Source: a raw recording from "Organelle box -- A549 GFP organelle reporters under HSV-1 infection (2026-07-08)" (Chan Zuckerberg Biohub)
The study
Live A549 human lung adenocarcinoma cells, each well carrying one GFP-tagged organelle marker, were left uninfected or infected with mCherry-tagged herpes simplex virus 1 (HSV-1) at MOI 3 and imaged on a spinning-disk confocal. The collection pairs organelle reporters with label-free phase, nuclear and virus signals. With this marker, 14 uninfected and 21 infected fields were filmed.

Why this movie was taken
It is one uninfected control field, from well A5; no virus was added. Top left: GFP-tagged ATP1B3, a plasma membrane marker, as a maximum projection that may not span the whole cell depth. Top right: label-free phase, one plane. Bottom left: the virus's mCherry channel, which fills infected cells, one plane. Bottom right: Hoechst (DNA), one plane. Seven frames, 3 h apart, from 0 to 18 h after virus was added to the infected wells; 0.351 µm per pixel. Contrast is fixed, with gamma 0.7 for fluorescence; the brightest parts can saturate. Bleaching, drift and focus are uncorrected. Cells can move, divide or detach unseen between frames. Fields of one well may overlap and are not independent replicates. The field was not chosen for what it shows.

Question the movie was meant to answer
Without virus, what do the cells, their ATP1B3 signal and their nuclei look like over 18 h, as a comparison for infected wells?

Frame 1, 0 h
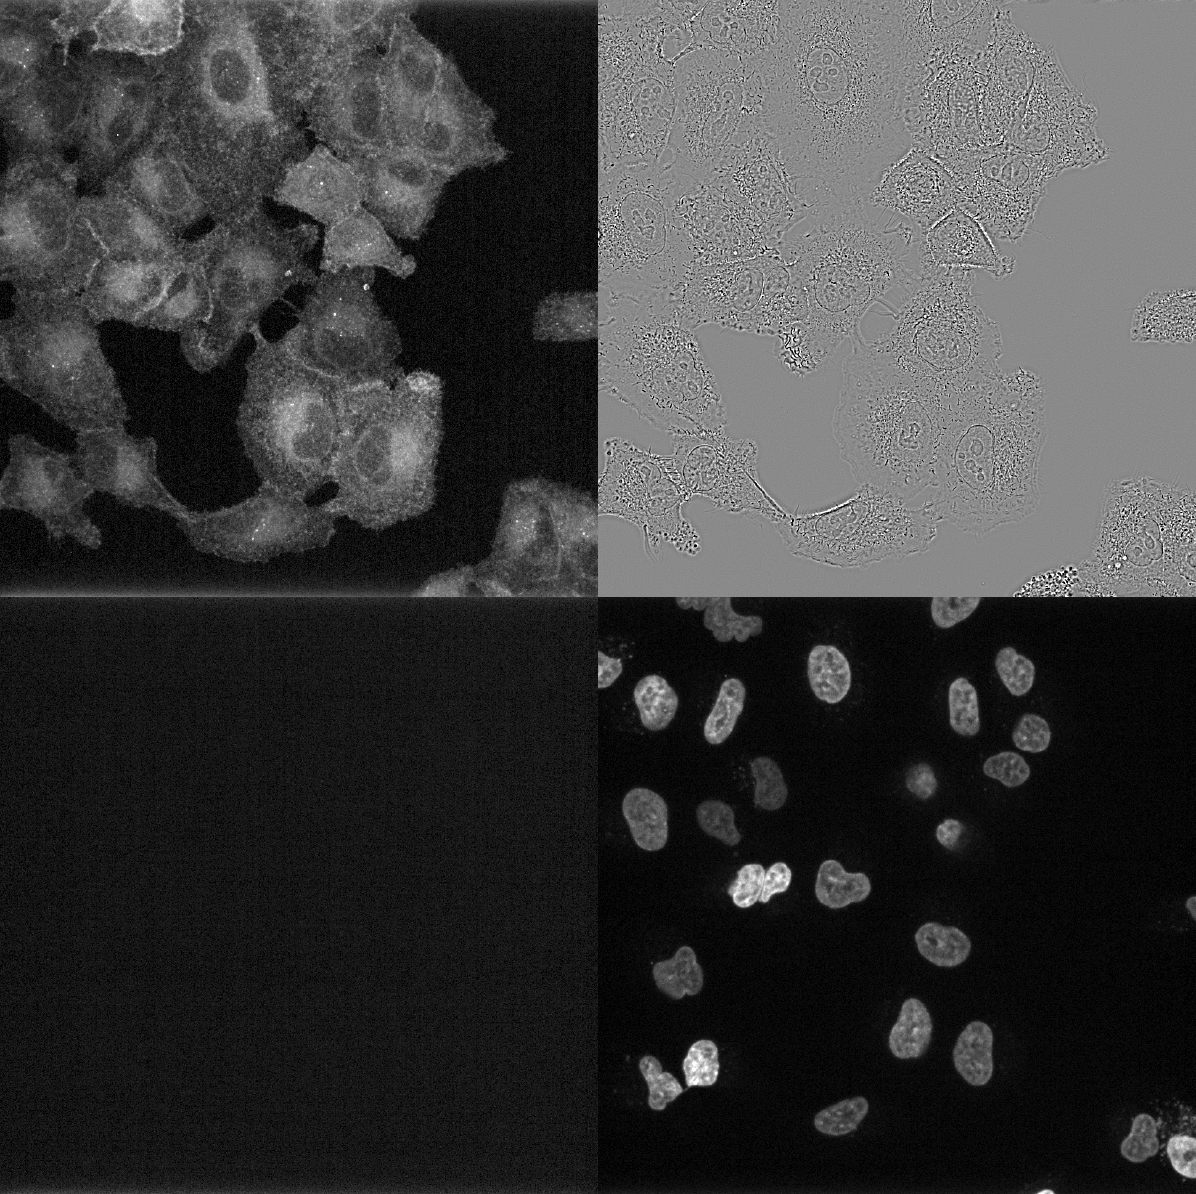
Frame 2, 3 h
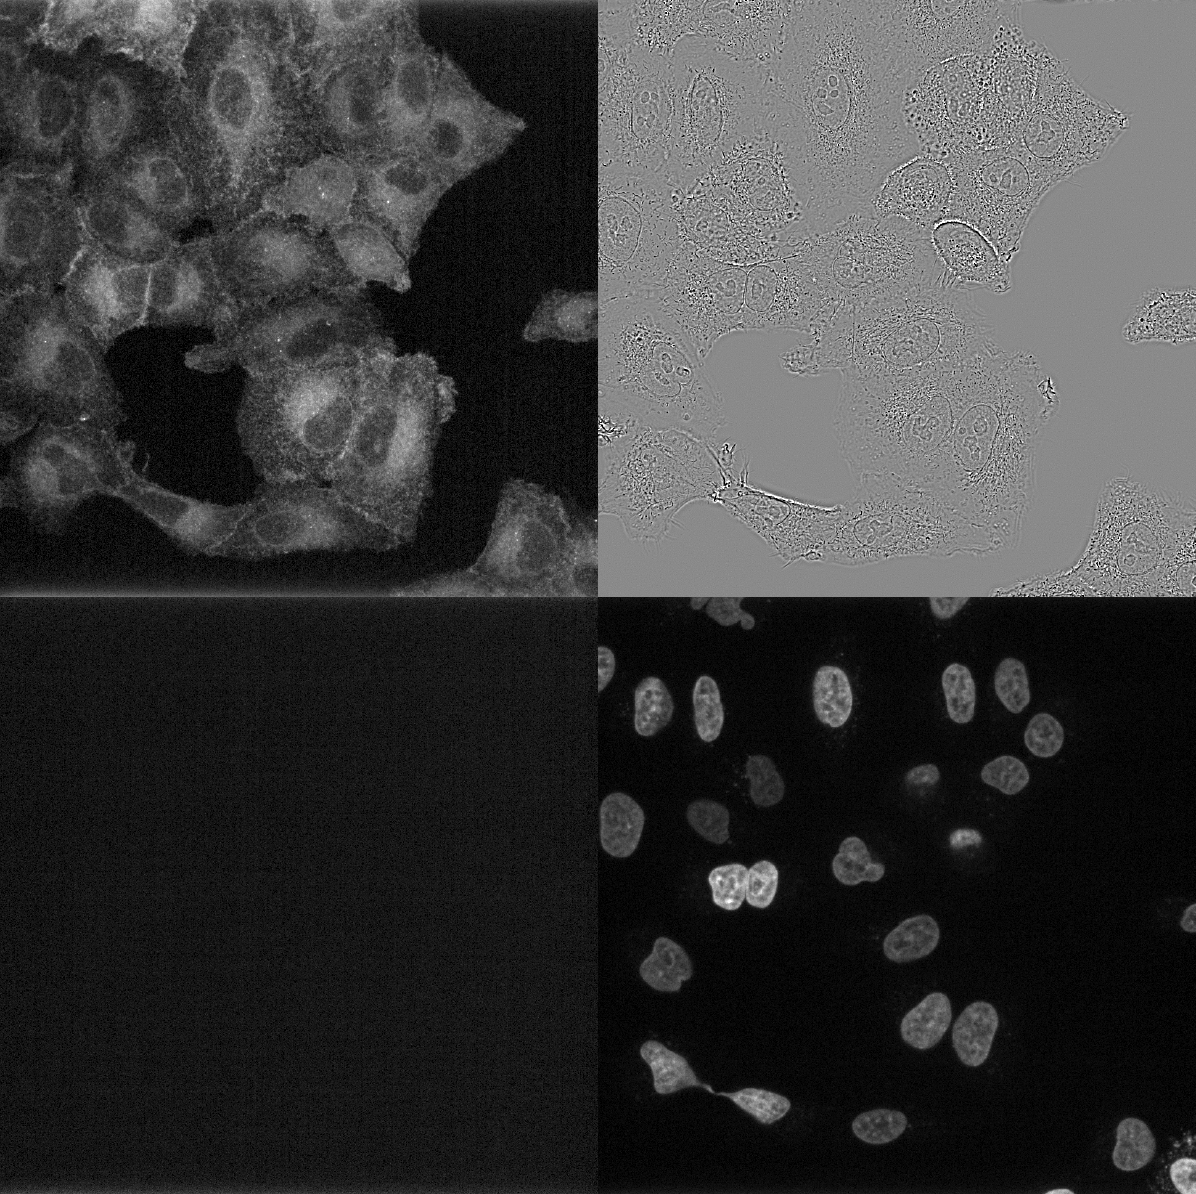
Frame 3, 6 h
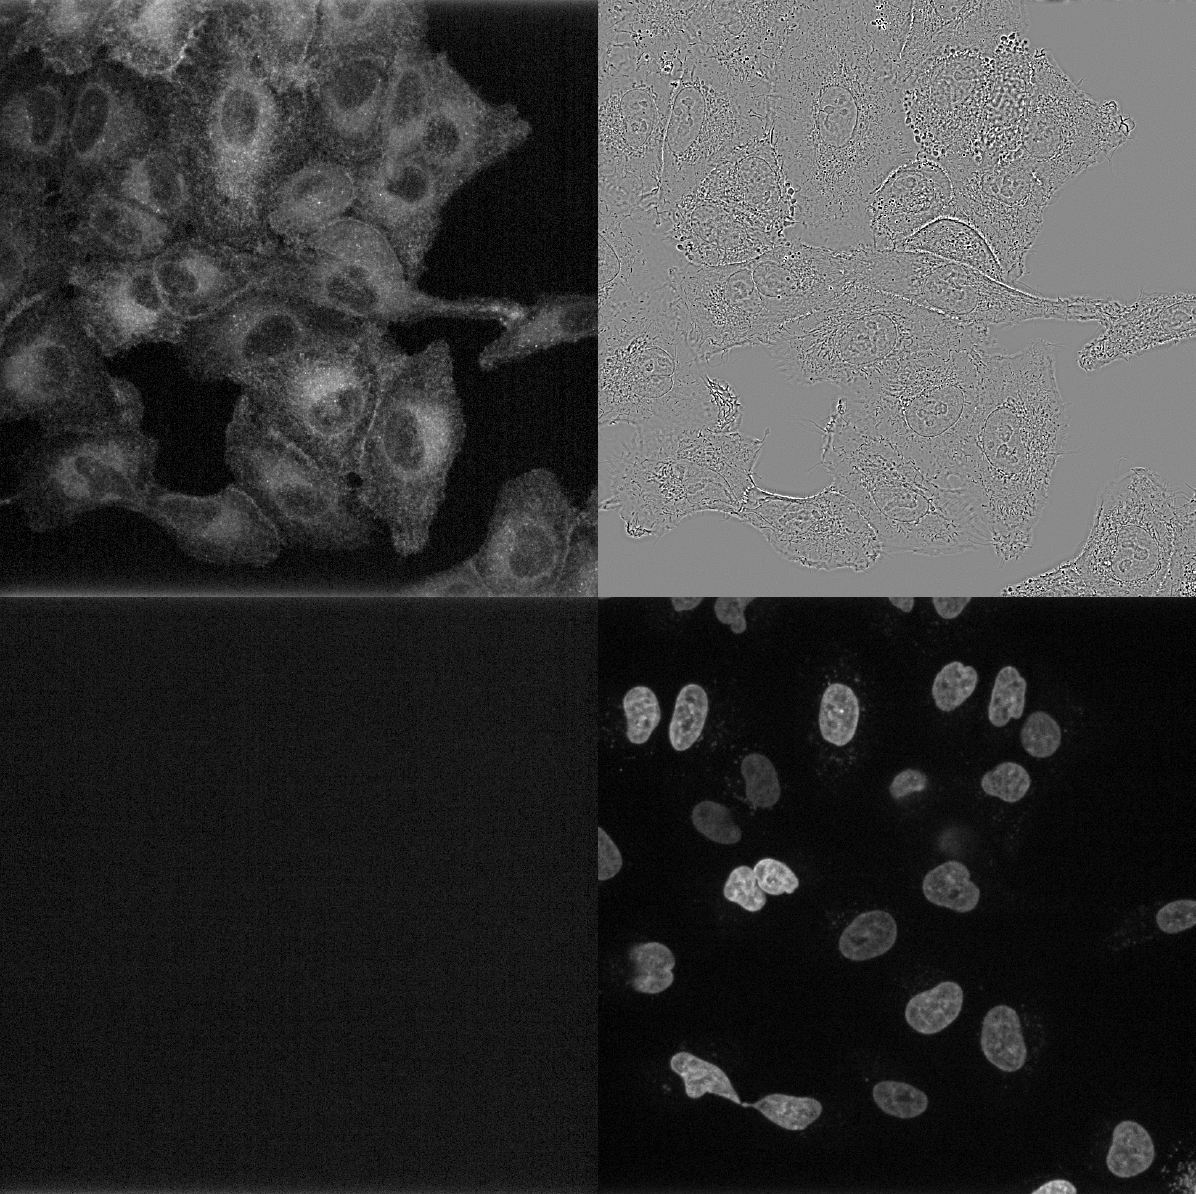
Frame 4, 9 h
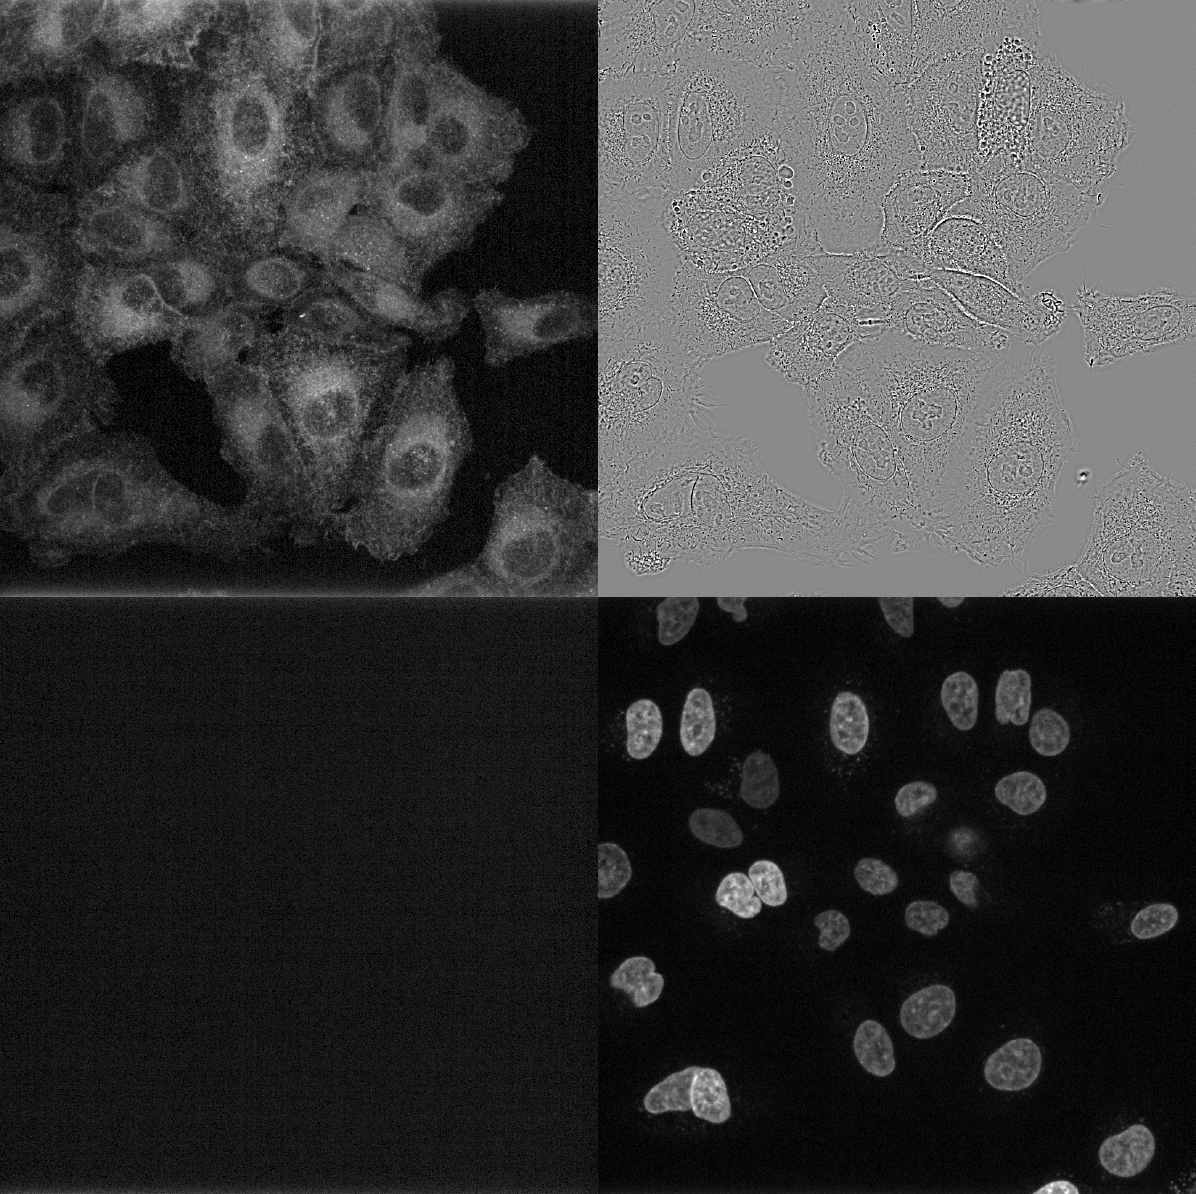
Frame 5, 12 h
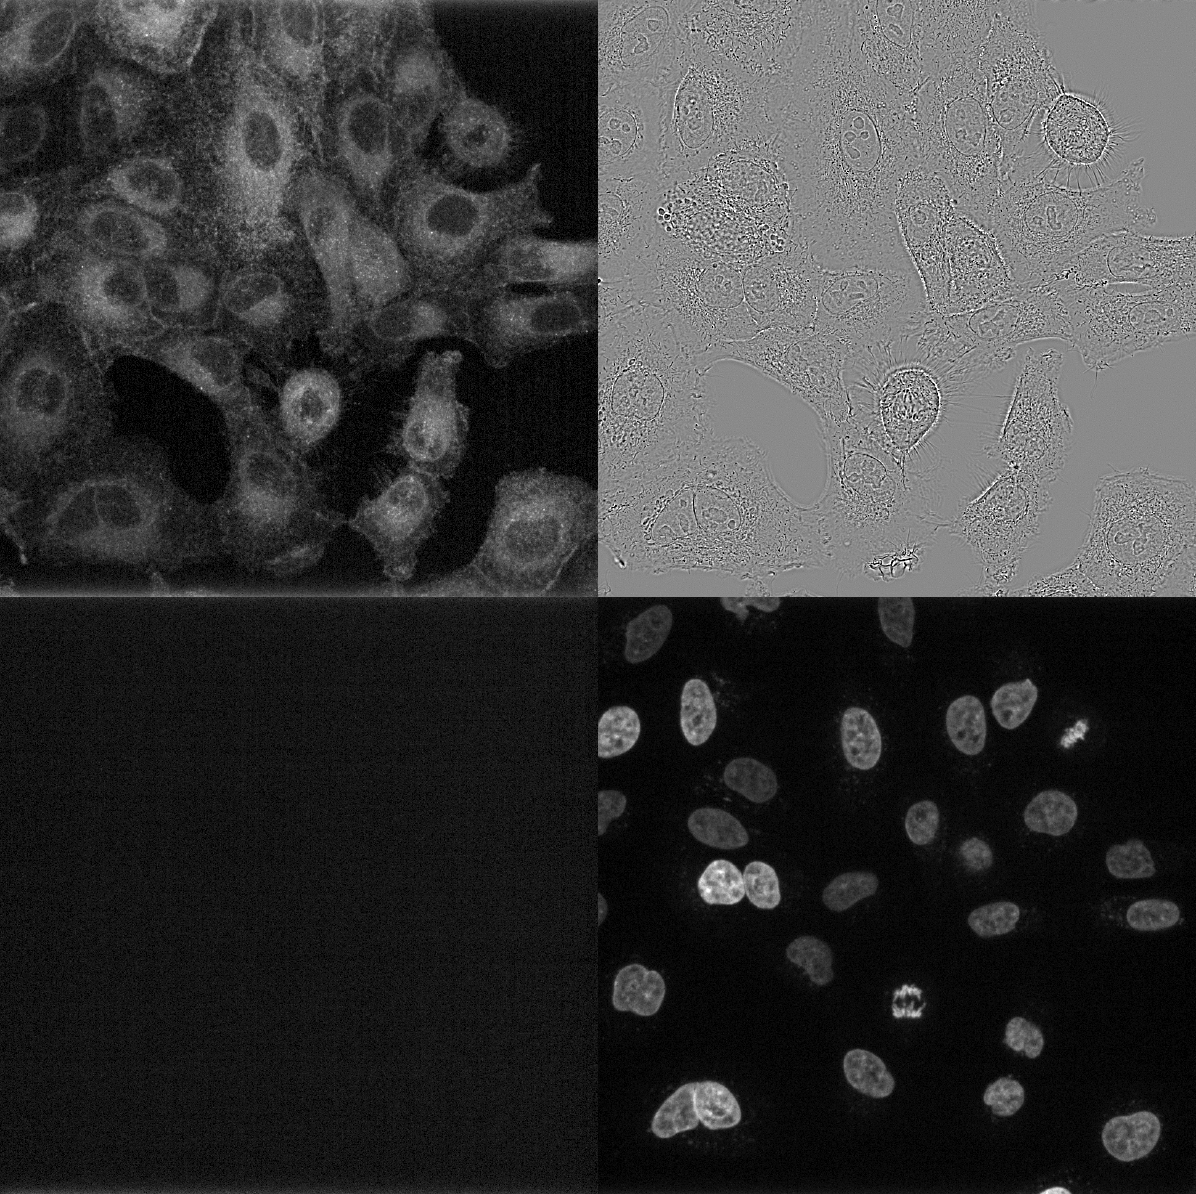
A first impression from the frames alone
A chromatin bridge stretches, disappears as its two nuclei collapse together, and ends as an apparent binucleate cell long after division. Frames show: a short Hoechst-positive thread joins the nuclei at 0 h. The nuclei are tapered and about 33 µm apart at 3 h, and still bridged at 6 h. They are pressed together without a visible bridge from 9 to 15 h, then lie about 20 µm apart at 18 h with one ATP1B3 pool and no membrane line between them. Known: chromatin trapped in a cleavage plane can delay abscission or reverse it. Inference: two interphase cells kept a cytoplasmic connection that reopened hours after spreading, and the taut link or cell contractility pulled the nuclei back together. Late cytokinetic regression of well-separated sisters is more unusual than early furrow failure. Bridge breakage with two overlapping cells remains possible.

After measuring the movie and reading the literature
DNA-tethered cell pair may have merged again
Two lung cancer cells joined by a thread of DNA moved apart and then their nuclei came back together, perhaps because the cells merged into one, a known result of an unfinished division, although the images cannot prove the merging.

The merger of these two cells is not proven. The test it needs is a missing border at 9-18 h, scored by a method that finds real borders at that time. I ran one. It found none in 0 of 9 target segments, but also missed 6 of 6 real late border segments, and phase between the nuclei at 18 h scored fairly high (percentiles 85-93). The absence of a border therefore rests on what the eye sees.

What is firmly seen is one pair of nuclei joined by a thread of DNA at 0, 3 and 6 h, with peaks of 74-82 over a background near 10. Their centres go from 18 µm apart to 34 and 32 µm, then about 16 µm at 9-15 h, when they touch, and 20 µm at 18 h. Area and DNA signal are conserved across the unseen 6-9 h gap. The first reader's description holds with two corrections. While the nuclei touch, loss of the bridge cannot be judged; only at 18 h is it absent from the imaged plane. And an ATP1B3 and phase line does lie between the nuclei at 9-15 h, at their contact, as two apposed nuclear envelopes could look.

The pair's own contact was detectable in phase in 3 of 3 frames at 0-6 h, when a cleft and then a narrow neck separated two bodies. Later there is, by eye, one outline and one granule zone around both nuclei, while one normal sister pair keeps separate rims and opposite ATP1B3 pools. I put a binucleate cell formed by late cytokinesis failure at about 60%, and two overlapping cells at about 25%. That they are sisters, how any reopening happened, and any pulling by the bridge are untested.

Could the data handling have produced this? A maximum projection can lay two thin cells over one another and make one apparent ATP1B3 zone. A single Hoechst plane can hide a thread, a single phase plane a border, and 3 h sampling hides the key event. None of these could create the 0-6 h thread or the change in distance.

Across 4 uninfected fields I saw 3 clear bridged pairs: two end with nuclei together (this one and D5_1, whose border was not tested) and one keeps its thread (A5_7).

The biology is in print. PMC3343085 followed human mammary cells with bridges: 3 of 14 became binucleate 4.6-12 h after anaphase, 5 of 14 broke and 4 of 14 kept a string. In HeLa, about 10% of cells with spontaneous bridges become binucleate (PMC12577367). The record has no paper. What is left as new is one untreated A549 example with unusually wide separation first.

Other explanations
1. Two separate cells lying over each other, bridge snapped or out of plane: about 25%. For: thin cells, late borders not detectable by the score even where real, phase percentiles 85-93 between the nuclei at 18 h, nuclei 19.6 µm apart at 18 h. Against: nuclei touch in one plane for 3 frames, a shared granule zone and single outline by eye.
2. One cell all along, incompletely furrowed or with a dumbbell nucleus: about 12%. For: the neck's lumen is not resolved, and ATP1B3 does not mark the contact at 0-6 h. Against: a visible cleft at 0 h, a phase line at the contact in 3 of 3 frames, two ATP1B3-bright zones.
3. Fusion of unrelated cells: about 2%; the shared thread argues against it.
4. Artefact or identity swap: about 1%; area, DNA signal and position are conserved.

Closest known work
PMC3343085 (opened): nearest. H2B-GFP time-lapse of human mammary epithelial cells; of 14 cells in the bleomycin series followed for 22 h, bridges broke in 5, 3 became binucleate 4.6-12.0 h after anaphase by furrow regression, and 4 stayed joined by a string; strings were still evident at 21.3 h. Same: persistent bridge, hours-late binucleation, and the persistent-string fate. Differs: other cell line, induced bridges, no nuclear separation or re-approach distances in the text I read. Left as new: one untreated A549 pair with nuclei 34 µm apart before coming together.
PMC12577367 (opened): HeLa; binucleation in about 10% of cells with spontaneous bridges and about 50% after ICRF-193. Differs in cell line and its focus on checkpoint genes.
PMC8699595 (opened): review; furrow regression is an established fate of unresolved bridges, citing Steigemann 2009 (not opened).
PMC12217976 (opened): unresolved bridges can lead to regression and binucleation; BLM focus.
PMC11090133 (opened): late regression in hepatocytes, without chromatin in the cleavage plane.
PMC13743039 (abstract only): C. elegans lem-3 mutants, DNA bridges and binucleate syncytia.

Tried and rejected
Border test: failed its late positive controls (0 of 6), so its 0 of 9 on the target is not counted as proof of absence. Not possible with these files: frames between 6 and 9 h, z-stack, midbody, lamin, actin or tension readouts.
Drift, repeated frames, saturation and identity swap as explanations: rejected. Residual bridge at 18 h: not found in plane by a filter that recovers the 3 and 6 h bridge. The straight-line ATP1B3 profile on the control sister pair was misplaced at 15 h; at 18 h it recovers the contact (120 vs about 85) but little beyond the nuclei. Thread profiles in A5_7 at 6 and 12 h included a nucleus and were dropped; at 9, 15 and 18 h the thread is 32, 29 and 24 over 13-18. Infected-versus-uninfected rates: too few events.

